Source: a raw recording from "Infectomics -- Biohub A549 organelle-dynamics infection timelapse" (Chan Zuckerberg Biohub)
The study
Live A549 human lung adenocarcinoma cells carrying fluorescent reporters are filmed over time on Mantis, a combined label-free and light-sheet microscope. With this marker the archive holds 45 fields given dengue virus at MOI 5 (five wells) and 9 uninfected control fields (one well).

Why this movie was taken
It is one of the dengue fields in a collection on organelle dynamics during infection; it was not chosen for what it shows. Left panel: fluorescence, green = SEC61B (endoplasmic reticulum), magenta = pAL40 (viral infection reporter). From general knowledge, not the record, flavivirus sensors of this kind are anchored in the endoplasmic reticulum and move into the nucleus once the viral protease cuts them. Right panel: label-free phase of the same field, one plane. 67 frames, 30 min apart, from 3 h to 36 h after infection (taking the archive's 'hours post perturbation' as the first frame); 0.227 µm per pixel. Fluorescence is a projection that may not span the cells' whole depth, shown at fixed contrast with gamma 0.7; the brightest parts can saturate. Bleaching, drift and focus are not corrected. Fields of one well can overlap.

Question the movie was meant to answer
After dengue virus is added, do the endoplasmic reticulum, the reporter's location and brightness, and the cells' shape and number change, and if so when and in which cells?

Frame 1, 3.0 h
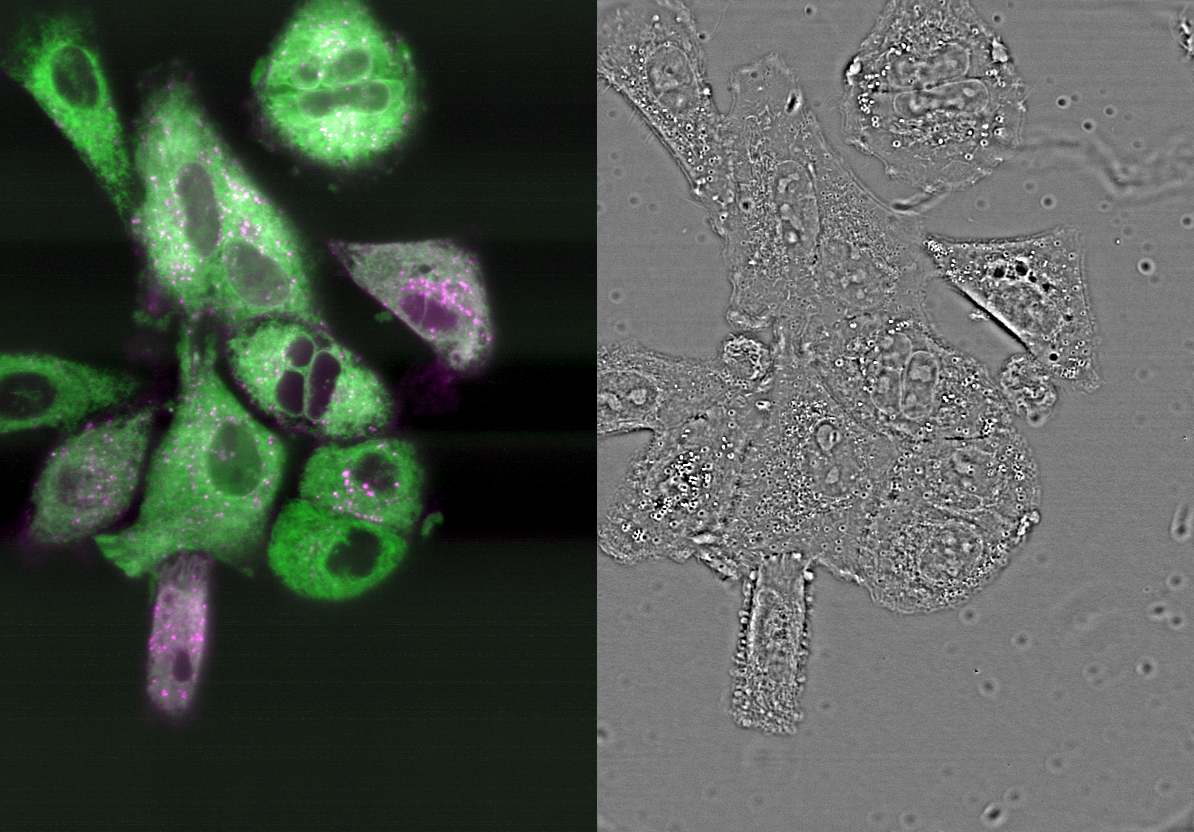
These A549 lung carcinoma cells carry SEC61B, a subunit of the ER translocon, so its signal maps the membrane system where dengue translates its polyprotein and builds replication compartments. The pAL40 reporter should, if it is the usual ER-anchored type, be cut by the viral protease and release a fragment into the nucleus. The experiment asks which cells make that switch, and whether ER reorganisation or cell death follows.

At 3 h, infection has probably reached only entry and early translation, and the ER looks intact: SEC61B fills the cytoplasm as a dense network, grows sparser toward the thin edges and traces smooth nuclear envelopes. About fourteen cells are spread, most in a loose cluster, with nucleoli and many small vesicles or droplets visible in phase. Two compact bodies each hold paired, lobed nuclear profiles facing each other across a thin boundary. They could be multinucleate, but two abutting sister cells each are likelier, and it is too early to attribute the lobing to virus.

The reporter varies between cells and lies largely in cytoplasmic puncta, possibly lysosomes or aggregates, over a weaker ER-like signal. The isolated triangular cell, low in SEC61B, already shows diffuse reporter over its nucleus. This could be baseline leakage or out-of-focus signal, so a later rise above this starting level matters more than nuclear signal alone.

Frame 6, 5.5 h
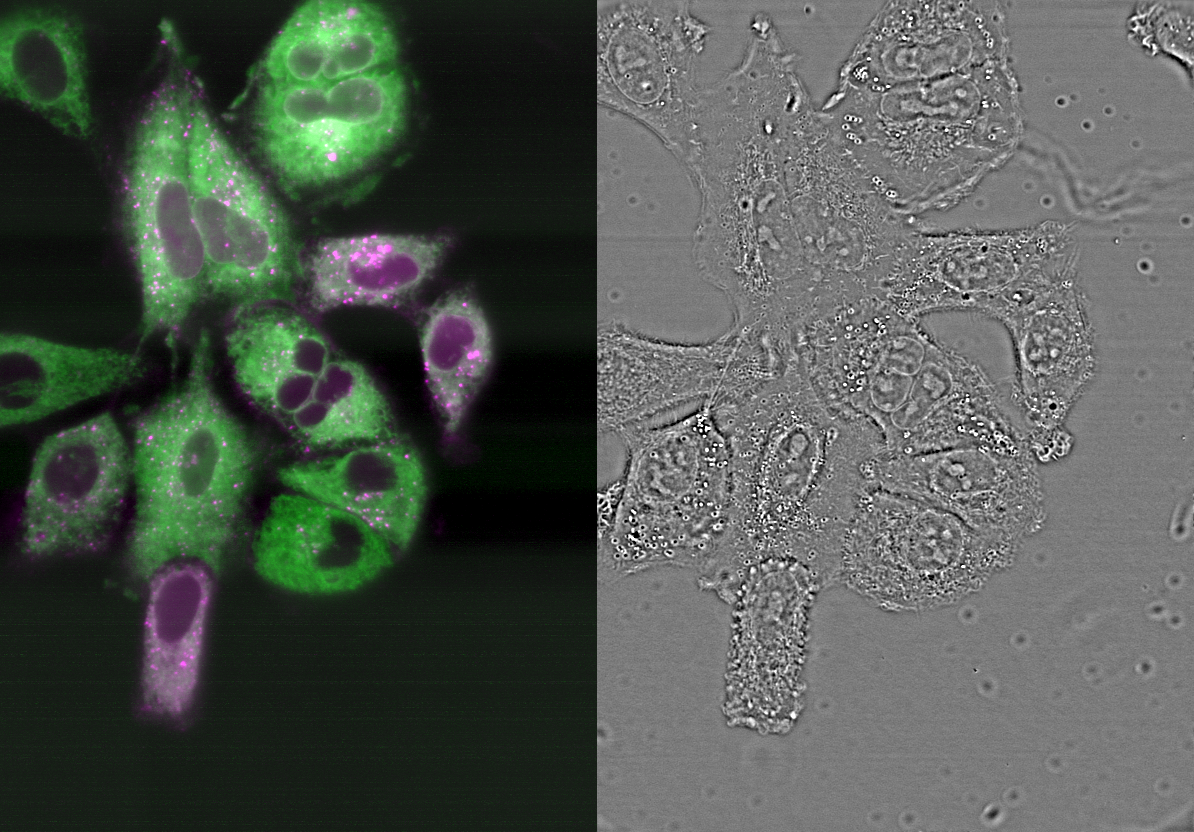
The triangular, reporter-rich cell has gone through mitosis, so carrying this reporter and meeting the virus have not stopped the cycle here. Between 3.5 and 4.0 h it rounded up on retraction fibres, with its ER pushed around a dark central zone probably occupied by chromosomes. By 4.5 h two daughters lay side by side, and by 5.5 h they had respread with re-formed nuclei, each inheriting bright pAL40 puncta.

Both daughters show diffuse nuclear reporter, as does the narrow rectangular cell, whose nucleus is now larger and clearer than at 3 h. Cleaved reporter could be accumulating, but the mother's nucleus was already positive, and mitosis opens the envelope and mixes soluble reporter with nucleoplasm. In the rectangular cell, a nucleus shifting into the imaged depth could explain much of the change. This is early for strong viral protease activity, so infection remains unproven.

Elsewhere the cells shift and change shape, while SEC61B still forms dense networks and intact nuclear envelopes, with no clear ER remodelling or death.

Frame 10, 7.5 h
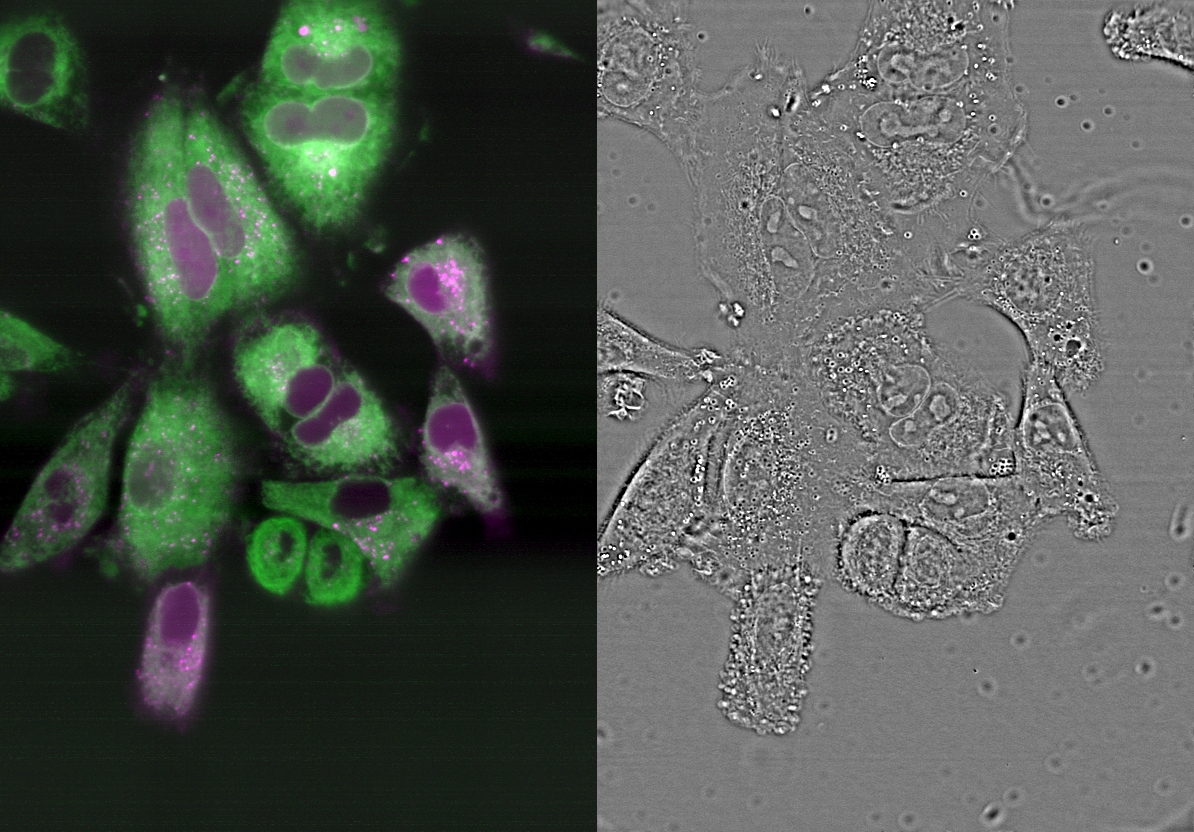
Two more cells have gone through mitosis, both SEC61B-rich and reporter-poor. The cell at the cluster's left margin is round on retraction fibres at 6.0 h, and by 6.5 h a small tapering cell with a re-formed nucleus lies there, probably one daughter with its sister at or beyond the field edge. The cell at the lower edge of the cluster stayed spread through 6.5 h, was round by 7.0 h, and by 7.5 h formed two compact daughters. SEC61B rings each dark, probably chromatin-filled zone around a central patch of ER, as expected when envelopes re-form around curved chromosome masses. This is mitotic ER remodelling, not a viral effect.

Diffuse nuclear pAL40 has strengthened modestly in both earlier daughters and in the two abutting nuclei of the large upper cells, and probably in the lobed nuclei. The flat cell beside the new division keeps a dark nucleus. Early reporter cleavage would fit, but so would nuclei reassembling and growing after mitosis or shifting in depth, and no cell switches abruptly.

In both bodies with paired nuclear profiles, lobes now connect, so each holds two lobed nuclei rather than four separate ones. ER elsewhere remains reticular, and I see no clear death.

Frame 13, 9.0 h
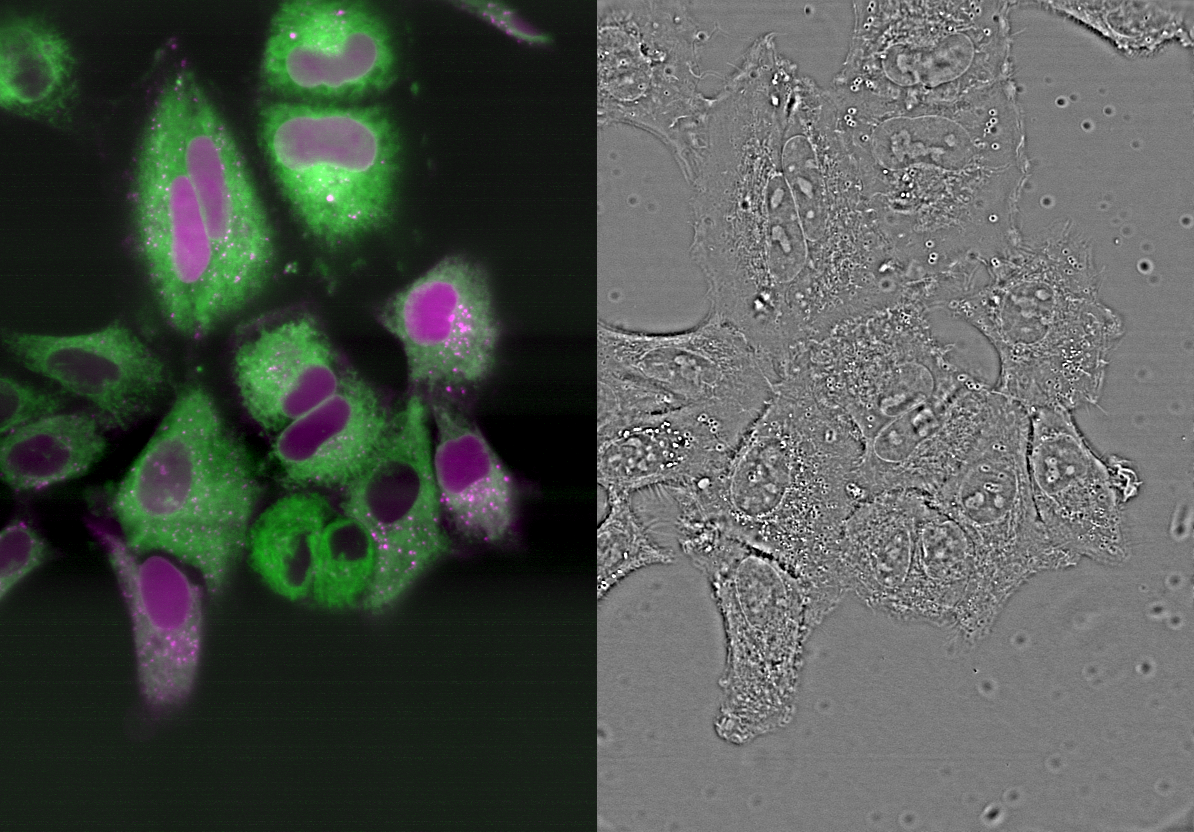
Nuclear pAL40 is now rising gradually in several cells that have not just divided, so mitotic mixing explains less of it. Diffuse signal strengthens in the abutting nuclei of the large upper cells, most clearly in one, and in the lobed nuclei beside them. The upper daughter of the triangular cell brightens most. Early protease cleavage is plausible: uninfected fields show no comparable rise by now, and a similar ER-anchored sensor in other dengue-infected cells begins to move at about 8 h [PMC9640912]. Changes in nuclear depth may add to it, and the flat cell's nucleus stays dark.

A further cell, the spindle-shaped one at the cluster's left side, has divided: it was round on retraction fibres at 8.0 h, two daughters by 8.5 h, and respreading by 9.0 h with moderately reporter-positive nuclei. Above it, two adjacent cells with reporter-poor nuclei now spread in from the left margin, probably the pair born at about 6 h. The SEC61B-rich daughters near the flat cell have flattened and enlarged nuclei that remain nearly reporter-free, so division alone does not load a nucleus.

A SEC61B-poor gap now separates the two upper lobed nuclei, so they belong to two adjacent cells. Interphase ER remains reticular, with no clear death.

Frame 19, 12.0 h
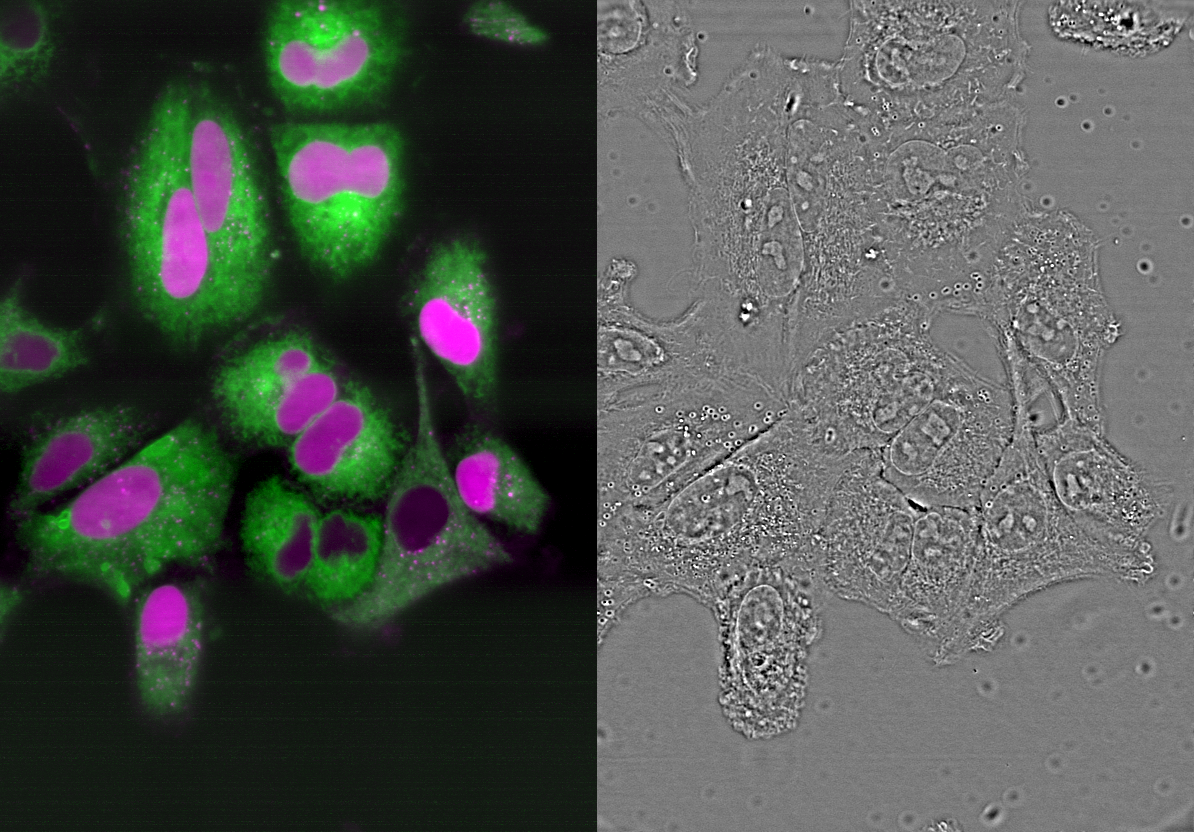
Viral protease cleavage now looks likely in many of these cells, because pAL40 is moving between compartments as well as brightening in nuclei. In the triangular cell's daughters and the rectangular cell, nuclear reporter climbs steadily, more than doubling since 9 h in the rectangular cell, while the cytoplasm loses reporter and reads increasingly as SEC61B alone. That is what is expected if ER-anchored reporter is cut and its fragment imported. The large polygonal cell left of centre, which I have not seen divide, also goes from weak to strong nuclear signal. In uninfected fields carrying the same markers, reporter stays cytoplasmic and nuclei stay dark at this time, so baseline leakage does not explain the switch.

The flat cell keeps a dark nucleus and cytoplasmic reporter puncta as it draws out a long, thin process. The SEC61B-rich daughters remain low, so neither illumination nor division explains the rise; later infection or slower cleavage could.

A small extra nuclear lobe or micronucleus becomes visible beside the central paired nuclei. The polygonal cell gains bright SEC61B patches near its margin from about 11.5 h, possibly early ER remodelling or local ER thickening. The rectangular cell shortens, but no cell clearly dies.

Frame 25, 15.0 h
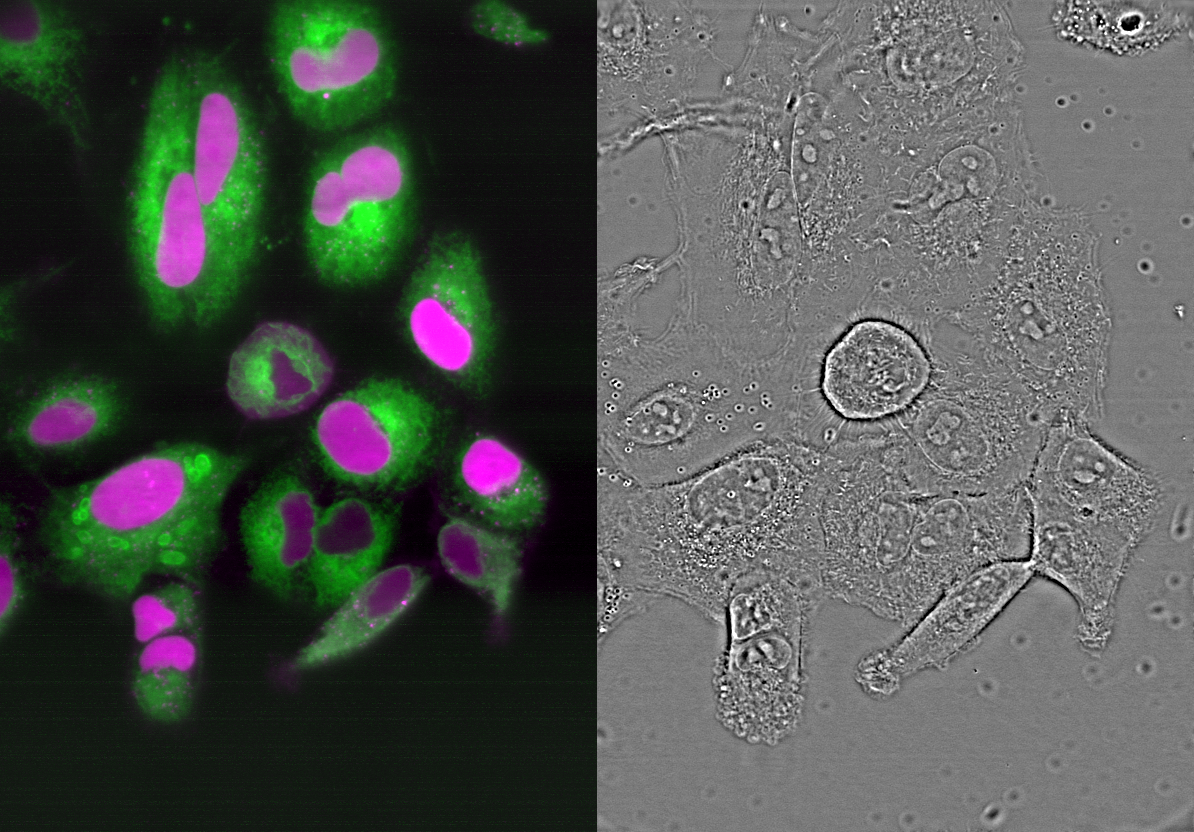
Three more cells enter mitosis, and one shows that most nuclear pAL40 is soluble. When the strongly positive rectangular cell rounds at 14.0 h, its reporter spreads through the cytoplasm and is sparse around the chromosomes; by 14.5 h it is concentrated again in two daughter nuclei. That fits a freed fragment being re-imported, which supports cleavage without proving the viral protease did it. The flat cell divides over the same hour, yet its daughters' nuclei are only faintly positive. One of the central pair rounds at 15.0 h, likewise dispersing its reporter. Its extra lobe had merged with the main nucleus by 14.0 h, so it was probably not a micronucleus, and the pair are two separate cells.

In the polygonal cell, the SEC61B patches resolve into persistent rings and ovals, probably ER whorls or dilated cisternae. Virus or SEC61B overexpression could cause them, and equally reporter-positive neighbours lack them. The upper right lobed nucleus cups a dense ER patch. No cell clearly dies.

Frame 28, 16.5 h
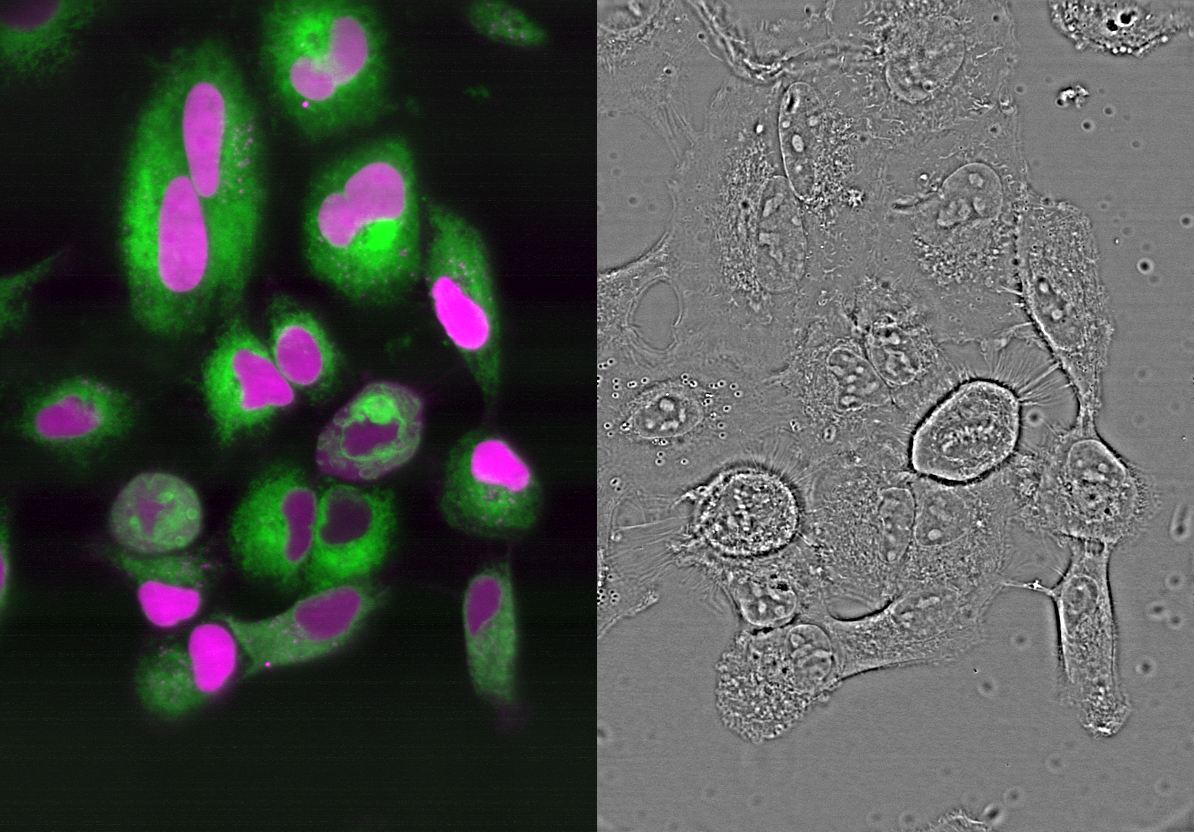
The remaining central cell and the large polygonal cell now enter mitosis, so strong nuclear pAL40 still does not stop the cycle. The polygonal cell loses its nuclear concentration of reporter between 15.5 and 16.0 h while still spread, flooding the cytoplasm, then rounds by 16.5 h. That order fits envelope permeabilisation before full rounding, and the rounding argues against a dying cell. Its SEC61B rings persist, with several still visible in the round cell, so they are stable membrane structures that mitotic ER remodelling does not quickly dissolve; their cause remains open.

The central cell's partner, already round at 15.0 h, has divided by 15.5 h, and its daughters reconcentrate reporter in their nuclei by 16.0 h, repeating the soluble-fragment behaviour. The other is round at 16.5 h, with ER surrounding an elongated zone that phase suggests is a metaphase plate.

The flat cell's daughters gain nuclear reporter modestly, perhaps from continued import or cleavage. One SEC61B-rich daughter stays darker than its sister. No cell clearly dies.

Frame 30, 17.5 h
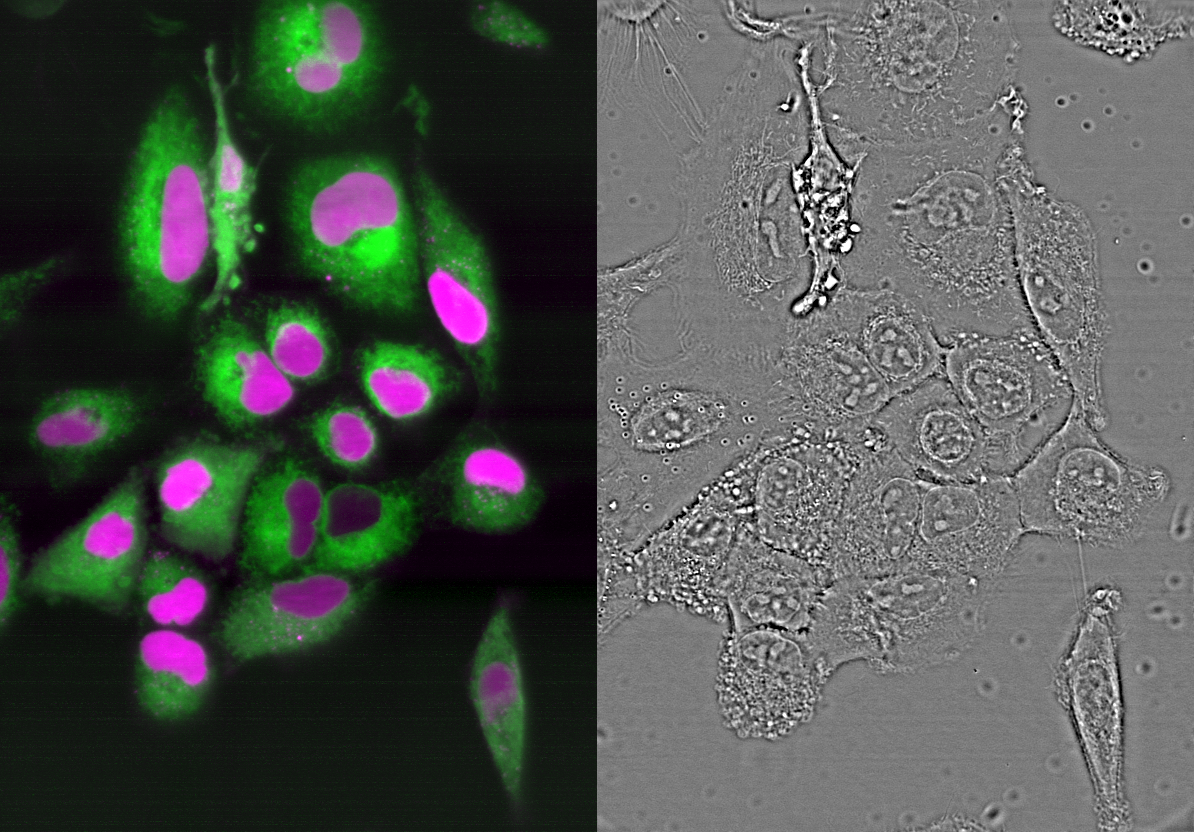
The first clear death in this field comes from one of the two large upper cells with abutting nuclei. Still flat at 16.5 h, by 17.0 h it has shrunk to a phase-bright body with SEC61B-filled blebs, and by 17.5 h it is a shrivelled strand with a small nucleus. Such rapid collapse and blebbing suggests apoptosis, though caspase activity is not reported. Its neighbour stays spread, confirming two separate cells. The dying cell's nuclear pAL40 was only moderate, and brighter cells survive, so reporter level does not predict death here; infection, imaging stress or spontaneous death could explain it.

The central and polygonal cells complete mitosis. The central daughters' blebs at 17.0 h contain reporter but little SEC61B, consistent with soluble reporter entering transient blebs that ER does not fill. All four daughters concentrate reporter in nuclei by 17.5 h, and they are respreading. The polygonal cell's SEC61B rings enter its daughters but become hard to detect by 17.5 h, so they may be dissolving or leaving the imaged depth.

